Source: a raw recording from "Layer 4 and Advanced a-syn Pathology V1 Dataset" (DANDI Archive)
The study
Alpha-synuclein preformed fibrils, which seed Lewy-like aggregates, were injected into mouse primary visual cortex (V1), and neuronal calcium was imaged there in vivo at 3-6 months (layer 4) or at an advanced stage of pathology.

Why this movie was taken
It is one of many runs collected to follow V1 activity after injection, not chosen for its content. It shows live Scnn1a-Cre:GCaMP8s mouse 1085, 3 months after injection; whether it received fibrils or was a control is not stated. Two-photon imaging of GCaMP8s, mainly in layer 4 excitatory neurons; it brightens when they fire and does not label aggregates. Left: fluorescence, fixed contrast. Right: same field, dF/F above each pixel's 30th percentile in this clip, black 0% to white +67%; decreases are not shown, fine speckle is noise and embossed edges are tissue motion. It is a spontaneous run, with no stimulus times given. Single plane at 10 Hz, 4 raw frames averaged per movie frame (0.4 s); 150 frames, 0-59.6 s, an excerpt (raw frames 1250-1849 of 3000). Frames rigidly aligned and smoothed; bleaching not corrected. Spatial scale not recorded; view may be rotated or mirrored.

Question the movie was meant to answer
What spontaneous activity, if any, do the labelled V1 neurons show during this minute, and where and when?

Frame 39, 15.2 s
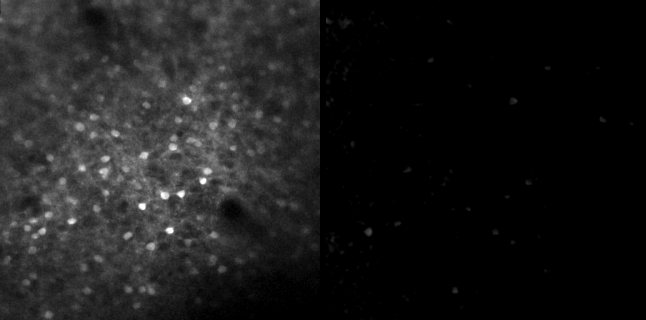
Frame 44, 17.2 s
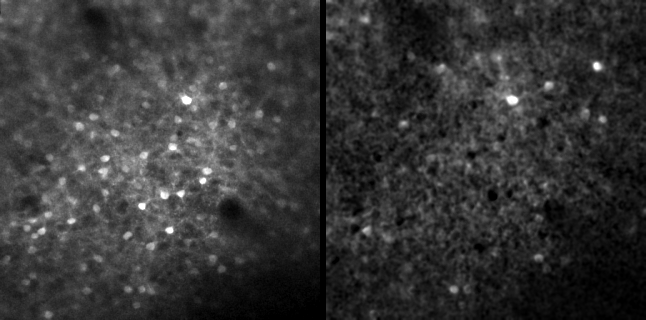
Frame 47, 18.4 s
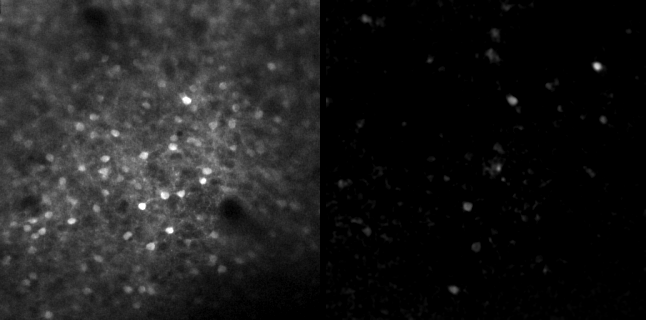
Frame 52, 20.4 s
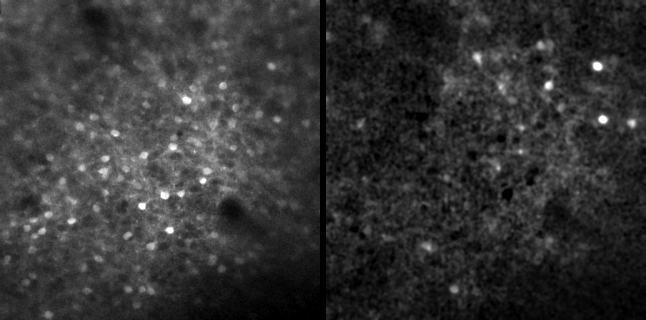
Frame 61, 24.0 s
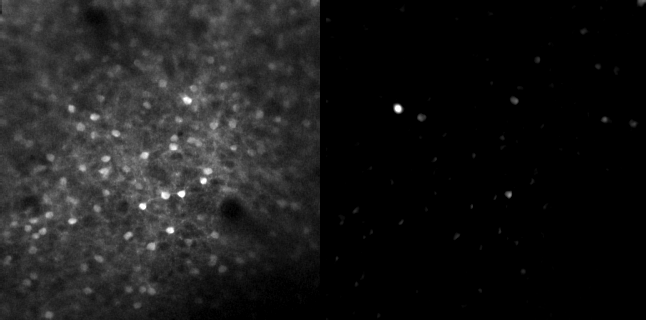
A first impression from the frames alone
A central neuron is raised in neuropil troughs and dark at many neuropil peaks. Seen: this soma is dark at 13.6, 17.2 and 22.0 s during neuropil rises, but raised in the low-neuropil frames at 35.2, 47.6, 49.2, 50.8 and 54.4 s. From 46 to 50 s the pair appear to take turns: the bursting cell at 46.0-46.8 s, this cell at 47.6 s, the bursting cell at 48.0 s, this cell at 49.2 s. Inference: this could be a cell inhibited or decoupled when shared input is strong. However, very bright cells gain little fractional signal from haze, and small depth shifts locked to the pulses could dim somata while lifting haze. The 29.2 and 35.6 s pulses, when several bright central somata rise, argue against a fixed artefact.

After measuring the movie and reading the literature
Central neuron follows the haze, not against it
A bright neuron that seemed to light up when its surroundings dimmed in fact tended to brighten with them in this one-minute clip, and showed no turn-taking with its neighbour; the illusion comes from a display that hides decreases, from shared haze, and from a half-minute lift in that cell's brightness.

Does one bright neuron (A, farther from the vessel) in this V1 field go quiet when its surroundings brighten, and take turns with its bright neighbour (B)? Neither is supported. What could not be tested comes first: no z stack exists, so axial movement is judged by proxies only, and out-of-focus haze cannot be fully separated from the cell's own calcium.

The first reader's frames are partly right. A is darker than its surroundings at 17.2 and 22.0 s, and 3 of 5 'raised' frames do fall in low neuropil. But the right panel shows only increases and the left is saturated in A, so I rebuilt A's trace from both (agreement r=0.9999 where both are valid).

Over 150 frames A rises with the neuropil: r=+0.33 after local subtraction, +0.45 after detrending, matched by no circular shift. It stays positive at subtraction factors 0 to 1.2; A is above its local median at 19 of 22 neuropil peaks and below it at 14 of 21 troughs. The reader's own refuting condition, zero or positive correlation after subtraction, is met. A strongly opposing synthetic cell would have given about -0.76. At factor 0.7, 0 of 130 ROIs in this clip and at most 1% in five others fall below -0.2; at factor 1.0, up to 4%.

Three things make the impression. Bright somata gain little fractional signal from haze (slope 0.52, typical of equally saturated neighbours). The display hides dips. And A's level stepped up near 29 s until about 56 s: 8 of its 9 raised low-neuropil frames follow that step. The step is seen; its cause is untested. Slow activity is my inference; slight axial drift would also fit.

Alternation fails: coincidence was below chance in none of 12 test variants. The raw excess of coincidences (15 of 19, p=0.007) is mostly shared neuropil: after regression 9 of 18, p=0.17, though larger events remain paired (8 of 11, p=0.007).

Against my reading: A-only frames at 47.6, 49.2 and 49.6 s; a weak +0.22 after 29 s; some negative windows, as in other bright cells; about zero correlation in the clipped version; and +0.09 once sharpness, which itself follows brightness, is added. These weaken positive coupling but do not produce an opposing cell. Vessel cores also follow the neuropil, so shared drive is not shown.

Averaging four frames hides alternation faster than 0.4 s; clipping and one-sided display helped create the illusion; the clip covers 600 of 3000 raw frames of one run. Varied coupling of V1 cells is known. Injection status is unknown, so nothing here bears on fibrils.

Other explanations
(a) Inhibited when shared input is strong: about 0.02. Predicts a negative relation after subtraction; measured +0.33/+0.45, and positive at every factor. Synthetic opposing cells (slope -0.5, unclipped, 200 runs) gave r=-0.76, range -0.82 to -0.70, so a strong effect would have been seen; a weak one masked by haze is not excluded.
(b) Weakly coupled ('soloist') cell: about 0.07. Slope and correlation lie within those of bright neighbours, and its 9 of 38 raised trough frames lie at the high end of, but within, the peers' 0-11.
(c) Pulse-locked axial movement dimming somata: about 0.03. It predicts bright somata fall at pulses; all 14 tested rise. Image similarity does fall with neuropil (r=-0.51), so some change of plane or activity accompanies pulses.
(d) Residual haze or gain: a contributor, not an alternative. Vessel cores follow neuropil (r=0.92, fractional slope 1.15), so the positive coupling is not evidence of shared drive.
(e) A-B alternation: no support in any of 12 variants; only alternation within 0.4 s is untested.

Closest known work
Nearest: PMC6557841 (opened, passages): in mouse V1, pyramidal cells show a broad range of spontaneous correlation with neighbours. Same: varied spontaneous coupling of excitatory V1 cells. Differs: layer 2/3, pairwise, no fibrils. Nothing is left as new here.
PMC13171287 (opened, passages): macaque V1/V4 soloists and choristers; cells can switch coupling with condition. Differs in species and method.
PMC5519560 (opened, passages): V1 neuropil coherent to at least 200 um. Same: field-wide neuropil, here blocks correlate 0.87-0.95 or more with the field mean (minimum 0.87, median 0.95). Differs: layer 2/3, gratings.
PMC5823956 (opened, passages): subtraction can create negative signals, hence several factors here. Method paper.
PMC8643497 (opened, passages): fibril-seeded mice, S1 layer 2/3, more spontaneous activity and whisking-related synchrony; no opposing cells in the passages read.

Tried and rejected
First registration script failed on an argument, rewritten. Left panel alone rejected for A because it is clipped. An unsaturated rim gave r=0.81 but is the part most exposed to haze, so it is not relied on. In the clipped-ROI version, subtracted A is about zero (-0.01); rebuilding the clipped pixels changed this to +0.33. Factors 0 to 1.2 tried, none negative. The 16.4-22.4 s stretch where A looks unresponsive still gives +0.48. My first statement that A and B usually fire together was narrowed after neuropil regression. Matching the field to the two other clips of this mouse failed: peaks 0.095 and 0.069, against 0.082 for another mouse; rotation not tried. Residual lateral shift at most 0.6 px.

